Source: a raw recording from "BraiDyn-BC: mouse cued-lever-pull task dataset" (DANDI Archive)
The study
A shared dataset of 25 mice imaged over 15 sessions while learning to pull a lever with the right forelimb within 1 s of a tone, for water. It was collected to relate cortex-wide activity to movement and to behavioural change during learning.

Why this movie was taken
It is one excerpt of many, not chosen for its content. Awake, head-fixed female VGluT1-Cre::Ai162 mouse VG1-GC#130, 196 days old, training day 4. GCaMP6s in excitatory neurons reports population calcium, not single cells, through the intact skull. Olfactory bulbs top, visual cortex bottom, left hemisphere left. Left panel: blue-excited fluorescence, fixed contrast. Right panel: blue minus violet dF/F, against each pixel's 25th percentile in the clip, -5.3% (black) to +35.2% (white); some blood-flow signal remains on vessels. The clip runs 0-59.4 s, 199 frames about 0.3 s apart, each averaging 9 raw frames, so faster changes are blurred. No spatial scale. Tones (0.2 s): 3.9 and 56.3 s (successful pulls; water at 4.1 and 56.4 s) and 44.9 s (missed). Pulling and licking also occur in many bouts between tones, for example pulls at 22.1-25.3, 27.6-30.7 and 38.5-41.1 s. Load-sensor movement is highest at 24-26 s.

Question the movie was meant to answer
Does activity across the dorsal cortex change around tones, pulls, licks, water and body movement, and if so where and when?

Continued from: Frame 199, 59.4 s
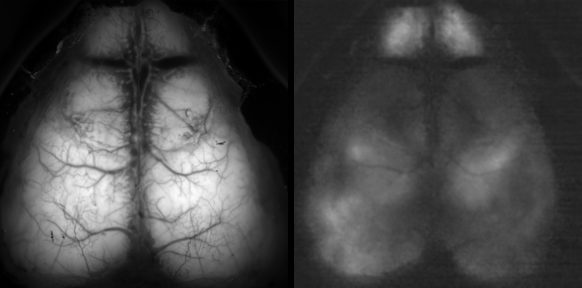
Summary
Excitatory populations across this mouse's dorsal cortex switch between a few shared states, which GCaMP6s reports as regional calcium. In quiet periods (3.3, 27.0, 43.2 s) most cortex lies near or below baseline. A medial frontal-retrosplenial-visual network fires abruptly, on both sides, at the tones at 3.9 and 44.9 s, but also without a tone at 17.4 and 21.3 s. All four volleys fall within about 0.3 s of recorded lick onset, so the network may mark arousal or the start of a movement bout.

A limb-orofacial state activates frontal, limb and lateral cortex while paired medial frontal zones stay low. It accompanies nearly every recorded pull and lick bout, self-paced or cued (12.3, 22.5, 28.2, 34.5, 39.0, 51.3 s). As episodes end, frontal cortex usually fades first, limb and often visual cortex persist, and the olfactory bulbs often rise late (25.8, 30.9, 59.4 s). The opening frame, with a pull recorded at 0.0 s, limb foci and raised bulbs, resembles 59.4 s, so it was probably the tail of an earlier episode. Motor output followed by sensory feedback and sniffing is a plausible explanation, not a demonstrated one.

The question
Partly. Activity clearly changes around movement. At 10 of the 11 recorded bouts after 0 s, frontal cortex rises within about 0.3 s of the first lick or pull; at 55.4 s it leads licking by about 0.5 s. In several bouts frontal activity fades near the end of licking (23.9, 29.5, 46.5 s) while limb cortex stays active as pulling continues, so licking and pulling can be partly separated, though each bout's fixed order confounds them. Around peak load-sensor movement, activity shifts backward (24.9-25.8 s). Forelimb bias varies: left at 11.7 and 18.6 s, right at 15.9, 28.8 and 57.0 s, so no consistent left bias marks right-limb pulls. Water adds no distinct response at 4.2 or 56.4 s.

Cortex jumps from quiet at two tones (3.9, 45.0 s), but licking starts within 0.1 s of each. The 56.3 s tone arrives with cortex already active and evokes no volley. In two other sessions from this mouse, seven tones evoked no comparable volley, and volleys occurred between tones. A tone response is therefore not established. The 44.9 s miss was a pull about 1.1 s after the tone, just outside the 1 s limit.

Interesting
1. Olfactory bulb signal is low as episodes begin (39.0 s) and often high as they end (59.4 s). Sniffing may resume after licking. The timing is moderately certain; the cause, which could include blood volume, is not. Record respiration and align bulb signal to breaths and to lick and pull ends.

2. The medial-visual network fires near lick onset with or without a tone (21.3 s), yet several bouts start without it, and at 37.5 s visual cortex bursts mainly on the right with no pull or lick. Other widefield work finds bilateral fluctuations strongest near the midline [PMC6510533]. Recurrence is well supported; its meaning is uncertain. Align volleys to tones and to lick onsets over many sessions with pupil and face video, repeating in darkness to test visual input.

3. Paired medial frontal zones stay low while surrounding cortex is active (12.3, 39.0 s). They may belong to an opposing network or be actively inhibited. The pattern is clear, but the mechanism is a guess. Image local interneurons during pulls, and silence these zones to test whether pulling changes.

